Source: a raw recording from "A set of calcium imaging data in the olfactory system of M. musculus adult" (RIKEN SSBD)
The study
In vivo two-photon GCaMP imaging of sensory neuron cell bodies, their axon terminals in glomeruli, and mitral/tufted cells, comparing activity during nasal airflow (natural breathing, artificial sniffing or continuous flow) and during odors at several dilutions.

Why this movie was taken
It is one trial of a series pairing odors (guaiacol, acetophenone) with periodic or continuous airflow. Here the odor is acetophenone 1:100 with periodic airflow, one artificial sniff per 0.6 s (inferred from labels and signals). The tissue is olfactory bulb, mitral/tufted cells, inferred to be dendrites in glomeruli; GCaMP variant not recorded. Both panels show the same 509 x 24 µm strip. Top: fluorescence (gray, lightly smoothed). Bottom: dF/F against the mean of 47-52 s (4 µm blur, detector offset not subtracted): black no change, red +30%, yellow +80%, white +150% or more, blue -25%, cyan -50%. Each of 207 frames averages 3 scans, 0.106 s apart, covering 47.0-68.8 s of a 76 s recording. Stimulus times are not recorded; odor onset at about 54 s is inferred from other trials of the series. No motion or bleaching correction. The trial was not chosen for its content and may be uneventful.

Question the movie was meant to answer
Does fluorescence along the strip change during periodic airflow and around the inferred odor time, and if so where, when and in which direction?

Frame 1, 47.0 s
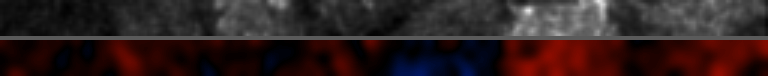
Mitral and tufted cells are the output neurons of the olfactory bulb. Each usually sends one apical dendrite into a single glomerulus, where the tuft receives glutamate from sensory axons that share one odorant receptor. Periglomerular and short-axon interneurons shape that input, partly by inhibition. GCaMP here reports calcium, probably in those tufts, entering through voltage-gated channels and NMDA receptors, so it follows activity with a lag of tens to hundreds of milliseconds. In other work, rhythmic airflow alone drives sensory neurons, at least partly by mechanosensation (PMC7378796), so an artificial sniff can excite some glomeruli. The trial asks how acetophenone adds to, or competes with, that rhythm.

At 47.0 s, about 7 s before the inferred odor onset, the strip crosses several patches of textured neuropil, probably separate glomeruli divided by darker gaps. The brightest patch sits about 13% above its own 47-52 s mean across its width, while the dim neuropil beside it is about 2% below. These values understate the calcium change, because the detector offset stays in the baseline. Such a patch-wide rise fits tufts sharing one input, probably caught in an active phase of the 0.6 s airflow cycle. High resting brightness may reflect expression as much as calcium. One frame cannot separate sniff-locked activity from spontaneous activity or a slight focus shift; recurrence each 0.6 s would.

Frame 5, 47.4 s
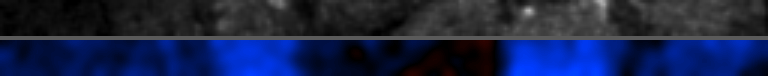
Calcium in the tufts falls from a peak to a trough within about 0.3 s, as expected if one burst of airflow-driven input ended and pumps and exchangers then cleared the calcium. The brightest glomerular patch is about 13% above its mean at 47.0 s, peaks near 18% at 47.1 s and is about 21% below by 47.4 s. The second bright patch, still at its mean at 47.0 s, joins that peak, is slightly more raised than the first at 47.2 s and reaches the same trough, so it trails by less than one frame.

The dim neuropil beside the brightest patch runs weakly opposite, moving from about 6% below its mean to slightly above it. Known phase differences between mitral and tufted cells (PMC7378796), shaped partly by periglomerular inhibition, could explain this. The neuropil texture stays in place, and the opposite sign argues against a simple focus shift. The fall fits half of a 0.6 s cycle, but repetition is still needed.

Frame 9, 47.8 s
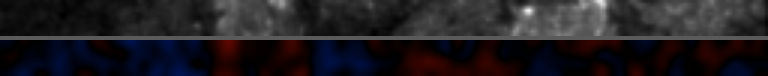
Airflow probably drove a second burst of input. Calcium in the brightest glomerular patch climbs from about 21% below its mean at 47.4 s to roughly 15% above at 47.6-47.7 s, then returns to its mean by 47.8 s. This peak comes about 0.6 s after the one near 47.1 s, matching the inferred sniff period, though two cycles cannot yet exclude a coincidental rhythm.

The second bright patch again trails slightly: it is still 12% below its mean at 47.5 s, when the brightest patch has nearly recovered, peaks at 47.7 s and stays slightly raised at 47.8 s. The neuropil beside the brightest patch again runs weakly opposite, dipping by up to 5% at 47.6 s. The dimmest neuropil, at the far end of the strip, rises and falls with the brightest patch. One patch in opposite phase beside others in step suggests that timing is set locally, by receptor input or inhibition. Because the mean includes the peaks, a trough below it need not mean inhibition.

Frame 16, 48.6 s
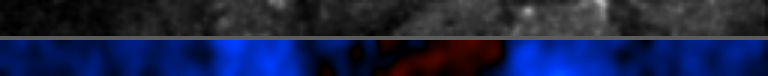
Airflow probably drove a third burst of input. The tufts sit in a trough at 48.0-48.1 s, and calcium in the brightest glomerular patch climbs from about 18% below its mean to 26% above within two frames, by 48.3 s. It then falls over about 0.3 s to a new trough, 19% below, at 48.6 s. A rise slightly faster than the fall fits synchronous calcium entry followed by clearance. Three peaks about 0.6 s apart make sniff-locked activity much likelier.

The second bright patch and the dim far neuropil now peak in the same frame as the brightest patch, so any lag of the second patch is shorter than the 0.1 s sampling.

The neuropil beside the brightest patch keeps its opposite timing: about 7% raised at 48.0 s, 3-4% below its mean at 48.3-48.4 s, raised again by 48.6 s. Its cells may be inhibited during the burst, or simply be excited later in the cycle. Rhythmic focus change remains possible, though the texture stays in place.

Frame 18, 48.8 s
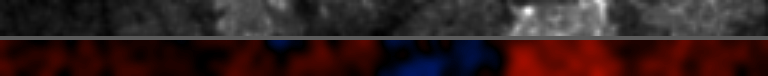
Airflow drives a fourth burst of input, about 0.6 s after the third and still well before the inferred odor onset. Calcium in the brightest glomerular patch recovers from about 19% below its mean at 48.6 s to 7% below at 48.7 s, then reaches 15% above by 48.8 s. Four evenly spaced bursts make a coincidental rhythm unlikely, and in repeat trials of this same strip under continuous airflow the 0.6 s rhythm is absent, which ties it to the sniff rather than to heartbeat or spontaneous bursting.

The second bright patch is again behind, 13% below its mean at 48.7 s and only 4% above it at 48.8 s. Its lag is small, shorter than one frame, but recurs. Slower or weaker receptor input, or stronger local inhibition, could delay these tufts.

The neuropil beside the brightest patch falls from above to slightly below its mean as its neighbour rises. Periglomerular inhibition could cause this, but so could clearance of calcium from its own later-phase activity.

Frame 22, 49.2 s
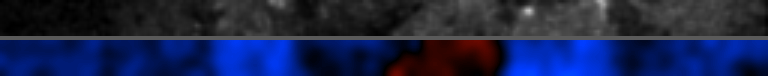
The fourth burst ends and the tufts clear their calcium, again within about 0.3 s. The brightest glomerular patch holds about 15% above its mean through 48.9 s, is back at its mean by 49.0 s and is 20% below by 49.2 s. The second bright patch peaks at 48.9 s and is still 8% raised at 49.0 s, so its slight delay recurs, in the fall as well as the rise.

The neuropil beside the brightest patch goes from 5% below its mean at 48.9 s to 6% above it at 49.1-49.2 s, while nearly all the rest of the strip falls. Clearance cannot raise calcium, so these tufts are probably excited later in the cycle or rebound after inhibition. The rise follows an oblique border that matches the resting texture, suggesting a separate glomerulus with its own sniff phase. That makes a uniform focus shift less likely, and this patch is also steady under continuous airflow, so ordinary heartbeat pulsation is an unlikely source.

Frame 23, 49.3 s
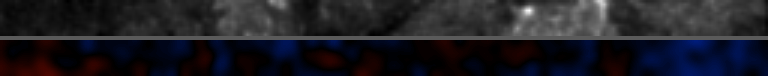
A fifth airflow burst is beginning, still well before the inferred odor onset. Within one frame, calcium in both bright glomerular patches recovers from about 20% below the mean to near it. Entry in a single 0.1 s frame is thus fast enough to cancel the trough, as in earlier bursts.

The dimmest neuropil, at the far end of the strip, is at or slightly above its mean, in step with the bright patches given its weak signal. The neuropil on the other side of the brightest patch is still about 6% below its mean, so its tufts probably receive input slightly later or more weakly in this sniff. The second bright patch shows no delay this time, as expected if its lag is shorter than the sampling interval.

The opposite-phase neuropil drops from about 6% above its mean to near it as its neighbour rises, again consistent with clearance, local inhibition, or both.

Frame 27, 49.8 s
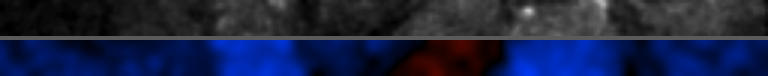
The fifth burst runs its full course, again driven by airflow, about 4 s before the inferred odor onset. Calcium in the brightest glomerular patch rises from near its mean to 17% above by 49.4 s, holds at 15% through 49.5 s, is back near its mean at 49.6 s and 17% below by 49.8 s. The peak again comes about 0.6 s after the last, at similar size, so the tufts show no obvious adaptation.

The second bright patch rises and falls with it, and so does the dimmest far neuropil at about half the size. Most of the strip therefore shares one sniff phase to within a frame, as expected if a common airflow pulse reaches many receptor types together. The neuropil beyond the brightest patch starts late but clears on time.

The opposite-phase neuropil dips 3-5% at 49.4-49.5 s, then climbs 4% above its mean by 49.8 s. That rise during everyone else's clearance favours later excitation or rebound from inhibition.

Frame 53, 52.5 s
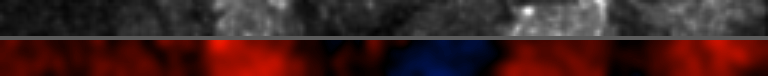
The tufts keep following the airflow rhythm, with no sustained change in level before the inferred odor onset at about 54 s. Calcium in both bright glomerular patches is raised at 50.7 s, below the mean at 51.6 s and raised again at 52.5 s. The two highs are 1.8 s apart, as are the troughs at 49.8 and 51.6 s, matching three 0.6 s sniffs.

Relative strength varies between sniffs. From 50.7 s the second bright patch peaks at 20-24%, up from 12-18% in earlier sniffs, while the brightest patch stays at 12-19% and the neuropil beyond it ranges from 6 to 17%. Receptor input or inhibition may differ from sniff to sniff, though sampling slightly different phases could add to this.

The opposite-phase neuropil is again about 4% below its mean during the highs and about 6% above it during the 51.6 s trough. At 50.7 s, tissue across its oblique border rises by 8% while it stays low, supporting a separate glomerulus.

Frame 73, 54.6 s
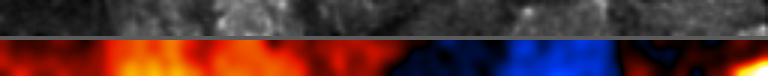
Acetophenone has probably reached the receptors, and selected glomeruli now receive input well beyond the airflow drive. Through 54.3 s the tufts still follow the sniff rhythm, with only modest rises. By 54.6 s, when that rhythm predicts a trough, calcium in the second bright patch is instead about 40% above its mean, and the dim neuropil next to it averages about 45%, exposing a sharp-edged, textured patch that is probably another glomerulus. A small area at the opposite end of the strip averages nearly 100% and exceeds 150% locally, perhaps the edge of a strongly tuned glomerulus.

The brightest patch drops 19% below its mean, but its baseline troughs are as deep, so this can still be an ordinary trough. The opposite-phase neuropil is about 4% low when it would normally be raised, a first hint of lateral inhibition or altered timing. The selectivity, with texture still in place, argues against movement; persistence over the next sniffs would strengthen the odor reading.

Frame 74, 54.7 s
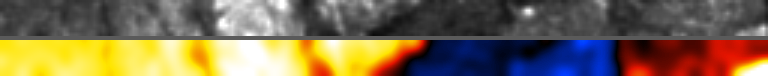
Odor-driven input now spreads across several neighbouring glomeruli, with calcium entering their tufts within a single 0.1 s frame. The second bright patch climbs from about 40% to 140% above its mean and becomes clearly the brightest tissue in the strip. The dim neuropil beside it reaches about 100%, and the dimmest far neuropil jumps from 15% to 95%. These tufts did not start together, the far neuropil coming last, which could reflect different receptor affinities for acetophenone as well as sniff phase.

The tissue across the oblique border also reaches about 80%, yet the opposite-phase neuropil just beyond it is about 7% below its mean. So sharp a step strongly supports two separate glomeruli. The neuropil beyond the brightest patch begins to rise too, to about 20%.

The brightest patch remains mostly 10-20% low, with only part recovering toward its mean. Lateral inhibition through periglomerular or short-axon cells is possible, but its next airflow peak is due only around 54.8-54.9 s; missing that peak would be better evidence.

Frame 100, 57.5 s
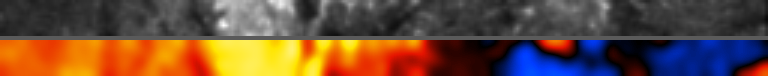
Acetophenone now reaches the driven glomeruli in pulses, once per 0.6 s sniff, while other glomeruli are held down. Calcium in the second bright patch reaches 150% or more in each early pulse and drops between them to about 100% at 55.8 s and 75% at 57.0 s. The dimmest far neuropil swings with it, its peaks falling from about 150% to 113%, which could reflect receptor adaptation. The neuropil beyond the brightest patch rises to 39% with the first pulse but is below its mean by 55.7 s.

Tissue across the oblique border is excited by the first pulse, to about 100%, then changes phase: from the second pulse it dips when its neighbours peak and rises when they clear. Inhibition recruited by the first pulse, or later excitation, could cause this. The opposite-phase neuropil keeps its timing, with swings nearly doubled.

The brightest patch averages about 15% low. It still rises slightly with each sniff from about 55.9 s, but to 8-15% below its mean instead of 12-26% above, as expected if lateral inhibition removes most of its airflow drive. In M/T glomeruli elsewhere, stronger excitation goes with stronger suppression of other glomeruli (PMC11908152). One part of this patch becomes raised while the rest stays low. In-plane shift is under 1 µm, and the same pattern returns in a repeat acetophenone trial but not with guaiacol, so it is probably local physiology rather than displacement.

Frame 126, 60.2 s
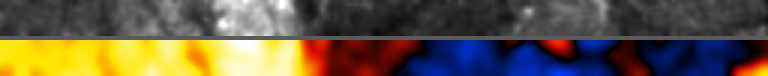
Sniffing strongly modulates a slowly weakening acetophenone drive. Calcium in the second bright patch peaks at about 143% in the sniffs near 57.9 and 58.4 s and at 130% by 59.7-60.2 s, falling to 63-75% between them. The dimmest far neuropil swings with it, its peaks declining from about 100% to 80% and its troughs from 30% to 20%. The incomplete troughs mean that each odor pulse arrives before calcium has cleared, and the declining peaks suggest modest receptor adaptation or growing inhibition.

Tissue across the oblique border still runs opposite: about 15-25% when its neighbour is highest and 30-55% when it is lowest. Later excitation or inhibition by the driven glomeruli could cause this.

The brightest patch keeps a small rhythm, its swing about a quarter of baseline and peaking roughly 0.1 s later in the cycle. Its peaks recover from about 7% below its mean to within 1-2% of it, while troughs stay near 13-15% below. The airflow input is therefore mostly suppressed, not abolished, consistent with lateral inhibition or reduced receptor input. A persistently raised area within the patch also appears in repeat acetophenone trials, which favours local physiology over a tissue shift.

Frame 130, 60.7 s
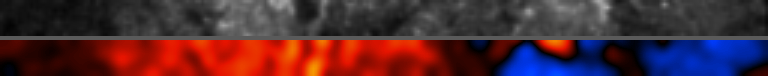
Acetophenone-driven input has paused or is ending, and the activated tufts clear calcium further than in earlier troughs. The second bright patch is near 120-130% until 60.3 s, then falls to about 33% by 60.7 s, where earlier troughs stopped at 63% or more. The dimmest far neuropil drops from about 80% almost to its mean. The sniff rhythm predicts a trough near 60.6 s, so this could be one deep inter-sniff trough or the odor leaving; a missing peak near 60.9 s would favour odor loss.

Tissue across the oblique border rises from about 15% to 35% by 60.4 s, while the opposite-phase neuropil recovers from 12% below its mean to about 10% above it. Stable neuropil position and opposing changes favour later excitation or release from lateral inhibition over movement. The brightest patch reaches its mean at the 60.3 s sniff peak and dips to only about 10% below by 60.7 s, less than its baseline trough of about 20%, so its suppression is already easing.

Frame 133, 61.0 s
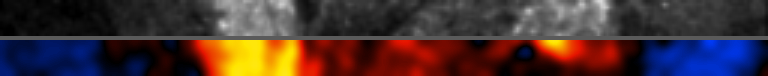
The odor drive is weakening, and airflow regains its full effect on suppressed tufts. Calcium in the brightest glomerular patch climbs from about 10% below its mean at 60.7 s to 8% above at 60.8 s and 22% above by 60.9 s. This is the first baseline-sized, airflow-timed peak there since the odor began. So quick a recovery fits release from lateral inhibition or restored receptor input.

The second bright patch begins rising one frame later and reaches about 72% by 61.0 s. That exceeds its baseline airflow peaks, so residual acetophenone, or rebound excitation, may still add drive. The dimmest far neuropil instead sinks about 8% below its mean, and the dim neuropil beside the second patch returns to its mean, so both miss this sniff. The 60.7 s alternatives thus divide by glomerulus: lower-affinity receptors may lose the odor first. The neuropil beyond the brightest patch remains about 15% low, so recovery is incomplete.

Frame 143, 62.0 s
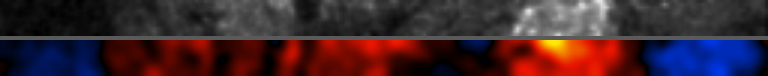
Acetophenone drive to the tufts keeps fading as the airflow rhythm re-emerges, so odor clearance or desensitization now looks likelier than one deep inter-sniff trough. Calcium in the second bright patch falls from about 74% above its mean to 43% at 61.3 s, rises again to 62% at 61.6 s, then drops to 8% by 62.0 s. It thus still gains calcium once per sniff, but about 0.1 s after the brightest patch and from a falling level, as expected if weak or late input is added to a waning odor response.

The brightest patch dips at 61.2 s, peaks near 35% at 61.5 s, dips to its mean at 61.7-61.8 s and is back near 32% by 62.0 s. These swings match the 0.6 s sniff and are baseline in size, but ride on a raised level, consistent with lifted inhibition, restored receptor input or rebound.

The dim neuropil beside the second patch reaches about 9% above its mean by 62.0 s, a normal airflow peak, so the missed sniff noted at 61.0 s was temporary. The dimmest far neuropil stays 6-9% low and the neuropil beyond the brightest patch 15-20% low, with little rhythm in either, perhaps through lingering inhibition or adapted receptors.

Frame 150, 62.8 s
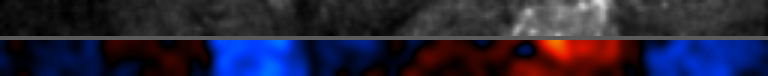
The glomerulus most strongly driven by acetophenone has now lost its airflow response as well, while its neighbours keep following the sniff. Calcium in the second bright patch is only about 12% above its mean at 62.1 s, 12% below by 62.5 s and 25% below by 62.8 s, with no rise at the 62.6 s sniff. The brightest patch instead peaks near 30% at 62.0-62.1 s and near 23% at 62.6-62.7 s, and the dim neuropil beside the second patch also rises by about 11% at 62.6-62.7 s, so the sniff itself still arrives.

The missed peak says more than the depth, since baseline troughs reached about -20%. In other work, odorant receptors also underlie the airflow response of receptor neurons (reviewed in PMC13116878), so adapted receptors could explain it; presynaptic or periglomerular inhibition and after-hyperpolarization are alternatives. Drive alone does not predict the loss, however. The dim neuropil was driven to about 140% yet still follows the sniff, whereas the neuropil beyond the brightest patch was driven only briefly, to about 39%, and stays 15-19% low with little rhythm. Adaptation alone probably cannot explain every loss.

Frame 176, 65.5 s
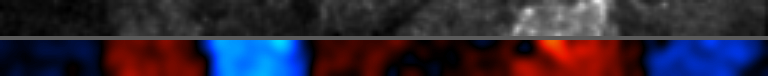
The tufts most strongly driven by acetophenone stay silenced through several sniffs, so the loss noted at 62.8 s was not a single missed sniff. Calcium in the second bright patch sinks from 25% below its mean to about 37% by 63.7-64.1 s, then stays at 35-39% below, with sniff swings of only 1-2%. That is below its baseline troughs of about -20%, so resting calcium has probably fallen too; in continuous-airflow trials of this strip it also sinks 20-25% after acetophenone, although no sniff rhythm is there to lose. Such a lasting fall fits receptor adaptation, with or without sustained inhibition, better than a brief after-hyperpolarization.

The sniff itself persists. The brightest patch is 26-27% raised near predicted peaks at 63.2 and 65.1 s and about 13% low at the 64.2 s trough, when the opposite-phase neuropil is slightly raised. The dim neuropil beside the silenced patch follows the same rhythm with peaks of 12-15%, larger than its 5-12% before odor, so general bleaching is unlikely and this glomerulus may be released from inhibition. The neuropil beyond the brightest patch remains 12-19% low, keeping about a fifth of its rhythm.

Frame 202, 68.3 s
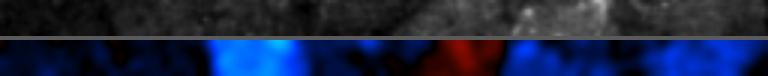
Airflow still drives the sniff-following glomeruli, and the tufts most strongly driven by acetophenone begin to follow it again from a lowered level. Calcium in the brightest patch reaches 19-28% above its mean near 65.6, 66.3, 66.8 and 67.4 s, and falls 10-16% below it near 66.0, 66.6, 67.1, 67.8 and 68.3 s. These times fit predicted peaks and troughs of the 0.6 s cycle. The opposite-phase neuropil is raised by 3-13% in those troughs and near its mean in the highs, so its baseline phase has survived the odor.

The second bright patch stays 27-38% low, but now shallows at every sniff, to 31% below at 66.3 s, 30% at 66.9 s, 28% at 67.4 s and 27% at 68.1 s, deepening again to 36-38% in most troughs. Those repeated, growing peaks indicate a returning airflow response. The dimmest far neuropil also regains small peaks of 2-6%. The dim neuropil between them peaks at 16-22%, about twice its baseline. The neuropil beyond the brightest patch remains 10-19% low with a weak rhythm, so recovery differs between glomeruli.

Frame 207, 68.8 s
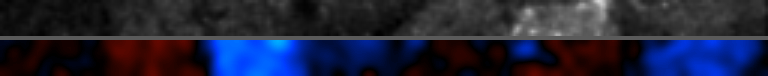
Airflow drives one more complete burst, and the tufts silenced after acetophenone follow it weakly. Calcium in the brightest patch rises from about 18% below its mean at 68.4 s to 17-19% above at 68.6-68.7 s, as the sniff rhythm predicts, then falls to 2%. The dim neuropil beside the silenced patch rises slightly earlier, to about 20%, roughly twice its baseline peaks, and the opposite-phase neuropil drops from 8% at 68.3 s to near its mean.

The second bright patch shallows from 36% to 24% below its mean during this peak, its largest swing since it was silenced, then deepens again. Weak airflow input has therefore probably returned onto lowered resting calcium, although stray signal from its responding neighbour could contribute. The dimmest far neuropil also rises 2-4% above its mean at 68.6-68.7 s, a partial recovery.

The neuropil beyond the brightest patch stays 12-20% low. The recording thus ends with glomeruli at different stages of recovery, which points to local adaptation or inhibition. In-plane displacement is under 1 µm, so it cannot explain these patch-wide differences.

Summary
Mitral/tufted cell dendrites probably receive receptor-neuron input in glomeruli, where local interneurons shape it, and GCaMP reports the resulting calcium. From 47.0 to about 54.3 s, most of the strip followed a 0.60 s rhythm, about 12-26% above to 20% below its mean in the two bright patches and about half that in dimmer neuropil. The rhythm is absent in continuous-airflow repeats of the same strip, so the sniff drives it. One patch ran nearly half a cycle out of phase. At 54.6-54.7 s, probably as acetophenone arrived, the second bright patch, the dim neuropil around it and the far neuropil rose to 140-150% or more. They were then driven in a pulse per sniff until about 60.3 s, far-neuropil peaks declining from about 150% to 80%. Tissue across the oblique border was excited by the first pulse, then ran opposite to its neighbours. The brightest baseline patch averaged 10-15% low and kept about a quarter of its rhythm. It regained baseline-sized peaks from 60.9 s. The second patch instead sank 35-39% below its mean by 63.7 s, nearly without rhythm, and regained small sniff peaks from about 66 s.

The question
Yes: fluorescence changes with both periodic airflow and the inferred odor. Baseline shows repeated bursts (peaks near 47.1, 47.7, 48.3, 48.9 and 49.4 s; trough at 49.2 s), mostly in phase, with one opposite-phase patch. Around the odor, 54.7 s shows large increases in the second bright patch and its neighbours, beside a decrease in the brightest baseline patch; 61.0 s shows partial reversal, and 68.8 s lasting depression. The movie answers where, when and in which direction clearly, and cause only partly. Sizes are understated because the detector offset stays in the baseline, and rises above 150% are clipped. Stimulus times are inferred and no airflow trace is shown. In-plane shift stays under 1 µm; a small axial shift is not excluded, but the odor pattern repeats in a second periodic trial.

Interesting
1. The glomerulus most strongly driven by acetophenone lost most of its airflow response and fell below baseline. In guaiacol trials of this strip the brightest patch is driven instead and is the one left 15-20% low, with half its rhythm, so the depression partly follows drive and is not bleaching. Yet the dim neuropil, also strongly driven, later followed the sniff more strongly than before. Receptor adaptation fits other habituation work (PMC4585128), but inhibition must probably contribute. Imaging receptor axon terminals with longer recovery, with and without GABA-B blockade, would separate these.

2. The strongest airflow responder lost about three quarters of its sniff rhythm during odor and regained it within one or two sniffs as its neighbours' drive fell. Its mean stayed above baseline trough level, so the odor mainly removes airflow-driven calcium. In continuous-airflow trials each odor pulse lowers this patch slightly, which favours lateral inhibition timed to the pulse, though altered receptor input could contribute; confidence is moderate. Dual-colour imaging of terminals and tufts, with periglomerular or short-axon cells silenced, would test it.

3. One patch rose while its neighbours cleared calcium, kept this phase during the odor with swings nearly doubled, and kept it afterwards. The tissue across the oblique border joined it from the second odor pulse. Later excitation, rebound from inhibition, or direct inhibition by each pulse could explain this. The timing is well supported, the mechanism is not. Faster imaging with a recorded airflow trace and varied sniff periods would distinguish a fixed delay from rebound, and a calcium-insensitive fluorophore would exclude rhythmic movement.

